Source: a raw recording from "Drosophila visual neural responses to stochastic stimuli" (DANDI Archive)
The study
The authors image neurons of the motion-detection circuit in the optic lobe of living fruit flies by two-photon microscopy during visual stimulation. They alter ion channel expression in single cell types to ask how the timing of excitatory and inhibitory inputs to the direction-selective cells T4 and T5 sets the speed tuning of motion detection.

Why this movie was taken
It is one recording of many, collected to measure visual responses of individual cell types with and without channel manipulation. This is a control female with no manipulation listed; rec_15982488 has the same subject id. Axons of Mi1, an excitatory medulla input to T4, carry GCaMP6f (brighter when calcium rises; excitation 930 nm). One greyscale fluorescence panel, 0 to 59.69 s, 195 frames, each averaging 4 raw frames (3466-4245 of 10053). Times assume 13 Hz; the series header says 3 Hz, taken as an error. Scale is not recorded. The stimulus in this clip is not stored; stripes or uniform flicker are probably stray stimulus light. Stored frames appear motion-corrected; 158 raw frames shifted over 8 px were moved back, so black margins and jumps can be artefacts. 1 px smoothing, fixed contrast, enlarged 2x; orientation may be rotated or mirrored; no bleaching correction.

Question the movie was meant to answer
Does calcium in control Mi1 axons change over time during the visual stimulus session, and if so where and how fast?

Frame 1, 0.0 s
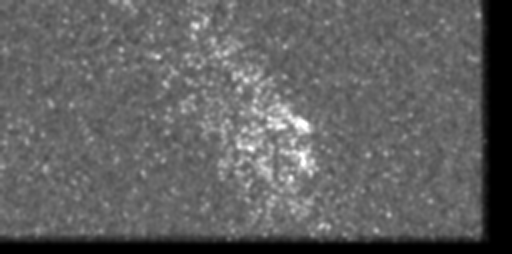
Mi1 neurons carry the ON signal of fly vision, and this frame catches a strip of their axons in the medulla with clear but uneven GCaMP6f fluorescence. From other work, each visual column contains one Mi1. Photoreceptors inhibit the lamina cell L1 when light rises, L1 then releases less glutamate, and because L1 inhibits Mi1 (PMC6079023), through glutamate-gated chloride channels, Mi1 depolarises. Calcium enters its axon terminal and drives acetylcholine release onto T4 dendrites in medulla layer M10 (PMC5435463, PMC6338461). T4 compares this excitation with differently timed inputs from neighbouring columns, so Mi1's kinetics help set the speed T4 prefers. This fly has no channel manipulation, so its axons give the baseline timing against which altered cells can be judged.

The labelled axons form a broad band of clustered patches, probably terminals of adjacent columns, though individual cells cannot be separated here. Patches along one margin are the brightest, while the rest of the band stands about half as far above the surrounding neuropil, where scattered specks are probably photon noise. One frame cannot say whether the bright terminals hold more calcium, express more indicator or simply lie better in focus. Only changes over time, shared by the axons but not the background, would reveal a response.

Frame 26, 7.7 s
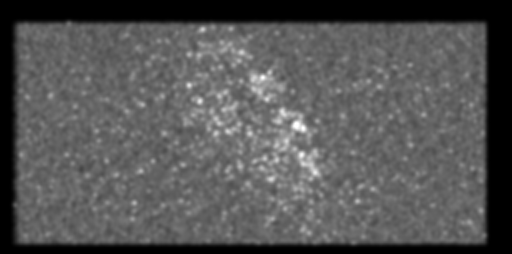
The Mi1 terminals rise and fall several times in this interval, as expected if calcium enters and clears repeatedly across many columns. The whole band drops to about two thirds of its starting level by 0.3 to 0.9 s, is back near it from 1.5 to 3.4 s, dips again at 4.3 to 4.9 s and recovers at 5.2 to 5.8 s. It then jumps at 6.5 s to its highest level so far, with several clusters on the bright margin standing out. Most of that jump is gone 0.3 s later, a smaller one follows at 7.4 s, and the band is low again at 7.7 s. The surrounding neuropil stays level, which argues against stray stimulus light.

In other work Mi1 answers a light step with a calcium transient and then a sustained plateau (PMC13211874), so both the second-long raised states and the sharper pulse are plausible ON responses that would raise acetylcholine release onto T4. The opposite row rises and falls with the margin, which favours a shared drive. The single-frame pulse at 6.5 s, with its suddenly crisp clusters, could still owe something to tissue passing through focus.

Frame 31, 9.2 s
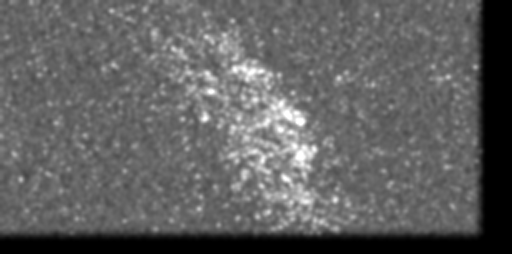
The Mi1 terminals brighten together at the end of this interval, best explained by calcium rising across many columns. From 7.7 to 8.0 s the band is low; by 8.3 s it has partly risen, with one cluster on the bright margin prominent, and it holds there through 8.9 s. At 9.2 s the signal grows by more than half within one 0.3 s step, in the opposite row as well as the margin, while the surrounding neuropil changes little.

An onset within 0.3 s is fast enough for voltage-gated calcium entry after ON depolarisation, and a broad brightening in the scene would probably recruit neighbouring columns together. The largest jump in brain position comes earlier, between 8.0 and 8.3 s, when the band rises only slightly, so sideways movement does not explain the larger rise. Movement in depth cannot be seen directly and remains possible. If this is calcium, T4 would receive more acetylcholine from several columns at once.

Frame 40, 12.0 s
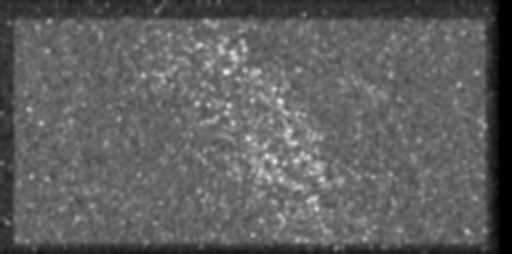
The Mi1 axons lose most of their shared brightening within about 0.6 s, as expected if calcium entry stops and pumps and buffers clear the terminals. The band has fallen slightly at 9.5 s, steeply by 9.8 s, and by 10.2 s only a few clusters on the bright margin stand out. GCaMP6f itself releases calcium with an off-rate near 200 ms (PMC5472182), so a fall this quick is within its reach and suggests calcium clears promptly from these terminals.

A weaker rise at 10.5 to 10.8 s includes both rows and fades by 11.1 s, then a small group stands out at 11.7 s. The first of these is shared along the band and exceeds photon noise, so it is probably renewed ON input to many columns. By 12.0 s the margin has lost its prominence while the surrounding neuropil is little changed.

The band's total signal falls, not just its sharpness, so smearing of terminals by brain movement would not produce this decline. A shift in depth could add to it, but the two rows dim together, as expected if the same arbor holds less calcium.

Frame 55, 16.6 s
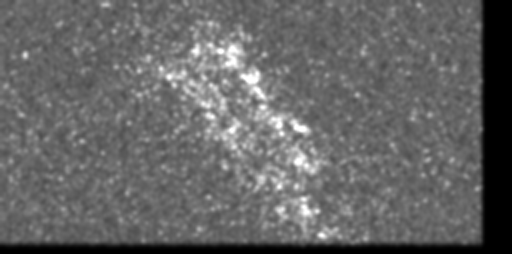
The Mi1 terminals leave a low state lasting about 3 s and climb to a shared level nearly as high as at 9.2 s, most simply explained by calcium entering many columns. From 12.3 to 14.8 s the band stays low apart from clusters near one end of the bright margin. It then climbs in steps over about 1.5 s: that end of the margin leads at 15.4 and 15.7 s, the rest follows by 16.0 s, and at 16.6 s both rows are bright while the surrounding neuropil is not.

The band keeps the same layout as it brightens: a narrow bright row, a broader dimmer row and a darker strip between them, as expected if one arbor gains calcium. Mi1 makes its largest group of arbors across medulla layers 8 to 10 (PMC6079023), so the rows are probably two of its levels. A slow climb through many columns would give T4 broad and growing excitation. The early lead at one end probably reflects columns receiving stronger or earlier drive, though terminals there may simply hold more indicator, and nothing shows cell-to-cell spread.

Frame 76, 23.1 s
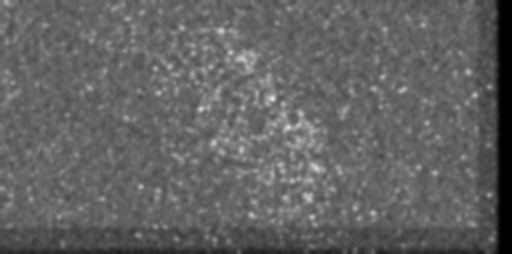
The Mi1 terminals lose the strong shared signal within about 1 s, then hold a weaker raised state for about 3 s before fading again, which fits calcium clearance followed by a second, smaller ON drive. The fall from 16.9 to 17.8 s brings the band from one of its highest levels to a low. Both rows recover by 18.5 s and stay raised, with dips, until 21.5 s, reaching about three quarters of the 16.6 s level at 20.9 to 21.2 s. At 21.2 and 21.5 s one cluster near the end of the margin is very bright while most of the band is fading, so the last of the drive may be local. By 22.8 to 23.1 s only faint patches remain.

In other work Mi1 calcium settles to a plateau while light stays on and returns to baseline when it goes off (PMC13211874), so a raised state of seconds does not require repeated pulses. Sideways brain position does not explain the swings: the tissue is displaced about as far at the low of 17.5 to 18.2 s as in the raised state around 20 to 21 s. Depth cannot be checked directly.

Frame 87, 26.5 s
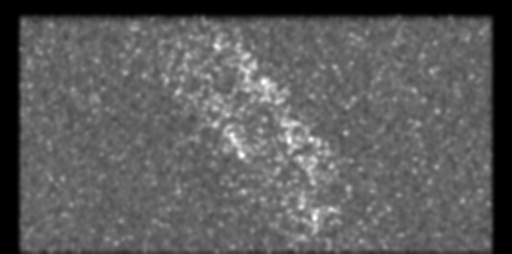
The Mi1 terminals stay in a low state for nearly all of this interval and then brighten together at its end, which fits several seconds with little ON drive followed by renewed calcium entry. One cluster on the bright margin stands out at 23.7 s and weakens by 24.3 s, but the band as a whole stays near its floor through 25.5 s. A slight lift at 25.8 s is lost again by 26.2 s. Then within 0.3 s the signal grows by more than half, and at 26.5 s both rows are bright while the surrounding neuropil is little changed.

The same two-row layout returns, as expected when the same terminals are driven again. The low persists through many different brain positions between 23.1 and 26.2 s, so it is not tied to one displacement, and at 24.3 s the tissue lay on the same side as at 26.5 s yet was dim. Calcium entry after ON depolarisation is therefore the simpler reading of the rise, although a depth shift cannot be excluded without a calcium-independent marker. During the low, Mi1 would probably have released little acetylcholine onto T4.

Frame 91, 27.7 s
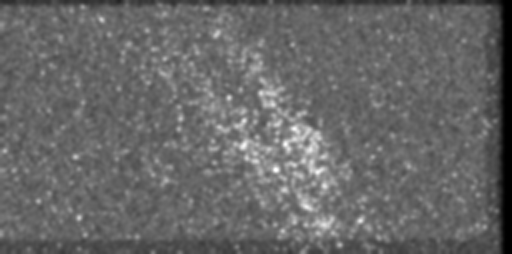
The Mi1 terminals hold their raised signal for about 1.2 s instead of falling within 0.6 s as they did after 9.2 s, so calcium entry is probably continuing rather than arriving as one brief pulse. The band stays bright from 26.5 to 27.7 s, highest at 27.1 s, while the surrounding neuropil shows only scattered flicker. In other work Mi1 calcium settles to a plateau while light stays on (PMC13211874), so a lasting ON stimulus could do this and would keep acetylcholine release onto T4 raised.

The signal also shifts along the band: clusters in one stretch of the bright margin stand out at 27.1 and 27.4 s, and by 27.7 s that half remains bright while the opposite end has faded. Columns may be receiving ON input at different times, or a tilting brain may be taking one end out of focus.

The shared brightness persists while the tissue's displacement changes greatly, so sideways position does not set it.

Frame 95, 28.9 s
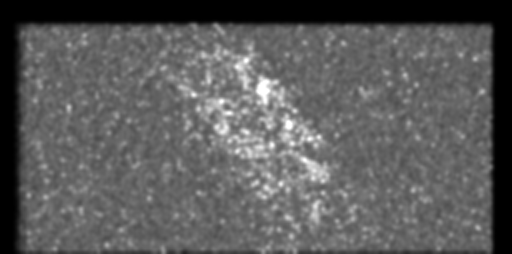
The Mi1 terminals lose part of their sustained signal and regain more than they lost within about 1.2 s, which calcium clearance followed by abrupt re-entry could produce. The band dims through 28.0 s, leaving one stretch of the bright margin raised, and reaches its low at 28.3 s. At 28.6 s the whole band nearly doubles in a single 0.3 s step, with several separate clusters along the margin strongly bright, perhaps terminals of different columns receiving renewed ON input. At 28.9 s it is still nearly as high, with some clusters fading, others strengthening and the opposite row bright.

Unequal drive across columns could explain the changing clusters, but so could slightly different parts of the arbor lying in focus. The recovery coincides with a large brain displacement, so movement may have contributed to its abruptness. It is unlikely to be the whole cause, because both rows rise together and keep their usual proportions. A rise this sharp, if calcium, would deliver a sudden shared increase in acetylcholine to T4.

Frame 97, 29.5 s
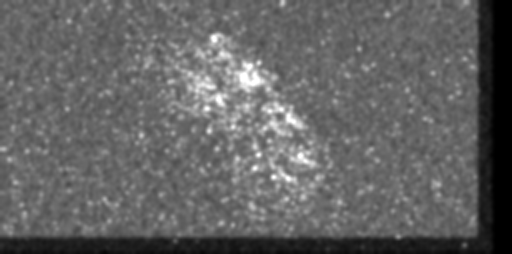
The Mi1 terminals stay bright through this interval, so the signal has now been raised for about 0.9 s since 28.6 s, and calcium entry has probably continued if the signal is calcium. The shared level barely changes from 28.9 to 29.5 s, and both rows remain bright, while the surrounding neuropil changes little. Sustained ON drive to several columns would do this and would keep acetylcholine release onto T4 raised.

Within that steady total the strongest signal moves: at 29.2 s the bright margin forms a nearly continuous strip, peaking near its middle, and by 29.5 s the half toward one end is strongest while part of the other half has weakened. Columns may be driven in turn, as a pattern crossing the visual field could do, but a small tilt or shift along the band would look similar, so these clusters cannot be assigned to particular Mi1 axons.

The tissue was corrected in nearly opposite directions at 28.9 and 29.5 s, yet the arbor is similarly bright at both, so sideways position does not set the shared level.

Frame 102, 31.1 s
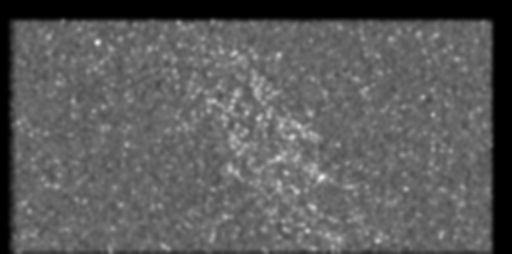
The Mi1 terminals fall back to a low state and stay there, as expected when ON drive ends and calcium is cleared. Most of the fall happens between 29.5 and 29.8 s, when the opposite row and much of the margin dim and two clusters on the margin stay raised. Those two lose their prominence by 30.2 s, and the band declines more slowly to a floor at 31.1 s. More than half the excess signal is gone within about 0.3 s, followed by a tail of about 1 s. GCaMP6f has an off-rate near 200 ms (PMC5472182), so the fast part is close to the indicator's own speed and the tail probably reflects the last calcium leaving the terminals. The late clusters may have held more calcium, or simply stayed in focus longer.

The low persists through several different brain positions, and the band's total signal falls rather than just its sharpness, so smearing does not explain it. The dim arbor still shows through faintly in the same place. Acetylcholine release onto T4 would probably have dropped as well.

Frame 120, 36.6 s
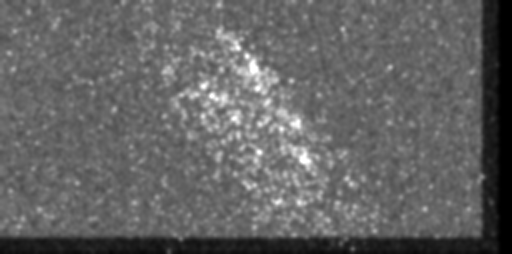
The Mi1 terminals remain in a low state for about 4 s, broken by one small shared rise, and then climb steeply to a strong peak, which would fit a quiet period followed by ON-driven calcium entry. The arbor is low at 32.0 s, lifts modestly along the margin and opposite row at 32.9 s, and is down again by 33.2 s. One marginal cluster stands out at 34.8 s, but the band as a whole is then at its lowest, from 34.8 to 35.4 s. The climb starts at 35.7 s and is complete by 36.3 s, with both rows bright there and at 36.6 s, while the surrounding neuropil barely changes.

The signal nearly triples in about 0.9 s, in steps, so drive is probably recruited across columns or builds up in each. Both rows rise in similar proportion, which favours more calcium in the same terminals over a gradual drift into focus. The strength of this late peak suggests that bleaching has not greatly weakened the indicator. T4 would go from little Mi1 excitation to broad excitation within a second.

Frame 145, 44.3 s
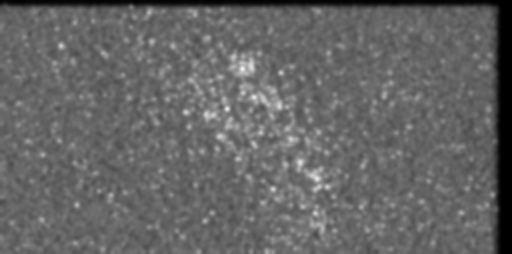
The Mi1 terminals stay strongly raised for about 2.5 s, sag, rise sharply once more and then drop into a lasting lower state, as expected if ON-driven calcium entry is sustained, briefly renewed and then ends. The band is high from 36.6 to 38.5 s, strongest around 37.2 and 37.8 s, with both rows involved. It sags from 39.1 to 40.3 s, then jumps within 0.3 s at 40.6 s and holds until 41.5 s, with two clusters near one end of the margin very bright at 40.9 s. By 41.8 s it has lost about a third of its signal in a single step, and from then to 44.3 s it stays low with only a few patches standing out.

Sideways position explains this poorly: the tissue sits in similar places at 40.6 and 41.8 s, yet the arbor fades sharply, while it is bright at both 36.6 and 37.8 s despite different displacements. Steps this fast are near the limit set by GCaMP6f and by the sampling of 0.3 s per frame, so a depth shift could sharpen them, but the seconds-long high and low states fit Mi1 calcium better. T4 would receive prolonged and then withdrawn excitation.

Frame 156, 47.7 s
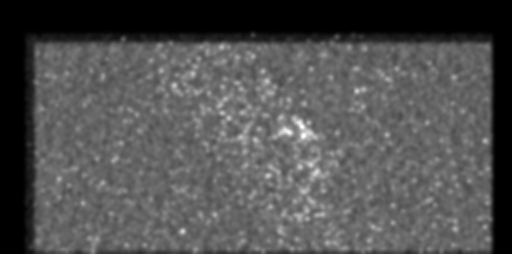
The Mi1 terminals stay mostly in their low state, with a small shared rise in the middle, so any ON drive here is weak. The band lifts slightly at 44.6 s and more clearly from 45.5 to 46.5 s, when patches strengthen along the margin and one stretch of it is most prominent. By 46.8 s it is low again and it remains so to 47.7 s, when one compact cluster on the margin stands out while most of the band is faint.

The modest rise involves both rows, as the larger ones do, and probably reflects a little calcium entering several columns at once. The last cluster could mean that a few columns keep receiving ON input or clear calcium more slowly, which would give T4 locally rather than broadly raised excitation. It is only modestly above what that stretch usually carries, however, and with so few photons per terminal a single frame's cluster shapes and thin strands should not be read as changes in the arbor or its depth. The cluster cannot be assigned to one Mi1 axon.

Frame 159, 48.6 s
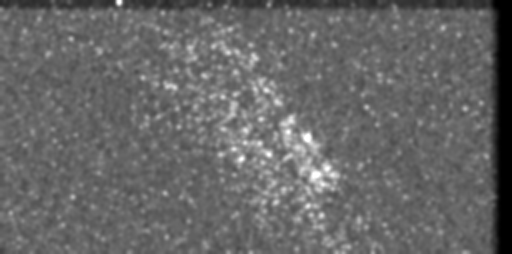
The Mi1 terminals go from a low state back to a shared rise along the band within about 0.9 s, consistent with ON drive again reaching many columns. By 48.0 s several clusters on the bright margin and part of the opposite row have strengthened, and the band's total signal has risen by more than half. At 48.3 s the total is unchanged although the prominent clusters differ, and by 48.6 s it has risen again, with a nearly continuous stretch of margin bright and the opposite row clearly visible. The surrounding neuropil changes little.

The rise therefore comes in two steps with a pause rather than a dip. Steps within 0.3 s suit voltage-gated calcium entry, and the shifting clusters at a constant total are probably unequal drive among columns, small shifts in the terminals imaged, or photon noise. Tissue position is similar at 48.3 and 48.6 s, so the last step does not come from sideways movement. The faint state of 47.7 s was short-lived, and T4 would again be receiving acetylcholine from many columns.

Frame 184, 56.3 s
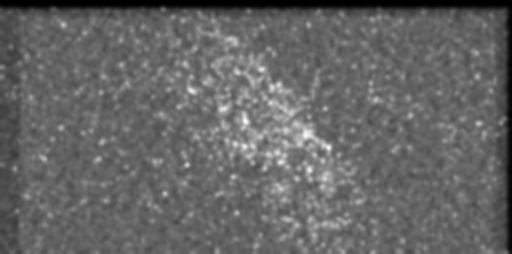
The Mi1 terminals sink over several seconds into a low state and then recover abruptly along the whole band, which fits waning ON drive followed by renewed calcium entry. The signal drops at 48.9 s, returns briefly at 49.2 to 49.5 s, sits at an intermediate level until about 51.4 s and reaches its floor at 52.6 s. It stays low through 55.4 s; a few separate clusters stand out at 55.1 s, but the band as a whole is still near its floor. It then more than doubles between 55.4 and 56.0 s. By 56.3 s it has eased a little, with both rows still raised while the surrounding neuropil changes little.

The slow decline is longer than GCaMP6f clearance needs, so drive probably faded gradually or came in weaker pulses. The recovery, in about 0.6 s, is as quick as earlier shared rises. Many columns were probably depolarised again, raising acetylcholine release onto T4. At 56.3 s the strip between the rows is unusually filled and a thin process, perhaps a neurite, lies outside the margin; both are briefly seen in one frame, so a short change of depth or noise may have shaped that frame, but the rise preceded it.

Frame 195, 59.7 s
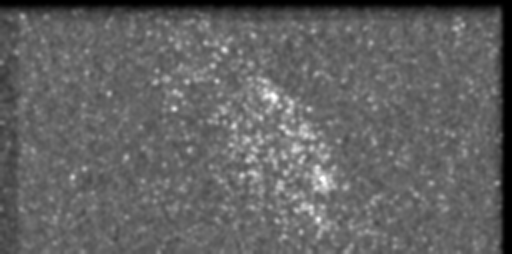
The Mi1 terminals stay mostly raised for the rest of the clip, with two shared peaks, as expected if ON drive continues or recurs faster than calcium can clear. The signal climbs from 56.3 s to one of the strongest peaks of the clip at 57.2 s, with both rows bright, and loses about a third within 0.3 s. It weakens further to a moderate level at 58.5 s, rises to a second peak at 59.1 s and has faded by 59.7 s, leaving two clusters on the margin prominent. The surrounding neuropil barely changes.

The level hardly changes between 57.5 and 57.8 s although the tissue's displacement does, again arguing against sideways position. The darker strip between the rows is back from 56.6 s, so the unusual layout of 56.3 s did not last.

Across the clip the raised and low states alternate with a cycle near 10 s, as a repeating light stimulus would impose; other work has used 5 s ON and 5 s OFF full-field flashes on Mi1 (PMC13211874), but what was shown here is not stored. Mi1 calcium therefore probably follows the stimulus across many columns, yet without its timing or a calcium-independent marker this clip cannot yield response kinetics.

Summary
Mi1 neurons, one per visual column, signal light increments. In other work, light increments reduce glutamate release from L1, which relieves inhibition of Mi1 (PMC6079023). Calcium then enters the Mi1 axon terminal and drives acetylcholine release onto T4, so Mi1 timing helps set T4's speed tuning.

Here the Mi1 arbor alternates between raised states lasting seconds and low states lasting about 3 to 6 s. It is mostly raised, with swings, until about 11 s, with sharp peaks at 6.5 and 9.2 s, then low until 15 s. Raised periods follow at 15.7 to 21.5 s (peak 16.6 s, with a low near 17.8 s), 26.5 to 29.5 s, 36 to 41.5 s, 48 to 49.5 s and 56 s to the end (peak 57.2 s). Lows are at 23 to 26 s, 31 to 35.4 s, 42 to 47.7 s (with a small rise near 46 s) and 52 to 55.4 s. The cycle is near 10 s, which suggests a repeating stimulus. The two rows of the arbor rise and fall together and keep their layout, so calcium is the most likely cause, although brain movement may shape single frames.

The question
Yes for the fluorescence, and probably for calcium. Signal above the neuropil averages about 2.6 times higher in the brightest tenth of frames than in the dimmest tenth, while the surrounding neuropil stays level. The change is shared by both rows and most of the band, and is largest in absolute terms along one margin. Shared rises take 0.3 to 1.5 s. Falls can lose a third of the signal within 0.3 s; after 29.5 s more than half the excess is gone in 0.3 s, with a tail of about 1 s. Smearing and sideways position explain little: frames that mix shifted raw images are equally sharp and bright, and displacement accounts for under a tenth of the variation. Another control fly, with sharply resolved terminals, shows similar swings with a 10 s cycle. A depth shift cannot be excluded without a calcium-independent marker, and times depend on the assumed 13 Hz. No stimulus-locked kinetics can be given.

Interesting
1. The Mi1 arbor has two rows, a narrow bright one and a broader dimmer one, with a darker strip between them in both high and low states. These are probably two levels of the arbor within medulla layers 8 to 10. I am confident of the pattern and unsure of its anatomy. A z-stack with a layer marker would test this.

2. Clusters along the bright margin do not always follow the shared signal: one end led at 15.4 s and outlasted the rest at 21.5 s, and the strongest stretch moved along the band from 28.9 to 29.5 s. Columns may be driven at different times, or the tissue may shift slightly along the band. My confidence that this is neural is low to moderate. Single-column stimuli with a co-expressed red reference protein would separate these.

3. Many columns brighten together about every 10 s. This could be a repeated full-field or patterned stimulus, or less likely a change in brain state or movement. The cycle rests on six repeats, so my confidence is moderate. Aligning the recording with the stimulus log, and imaging in darkness while recording fly movement, would distinguish them.

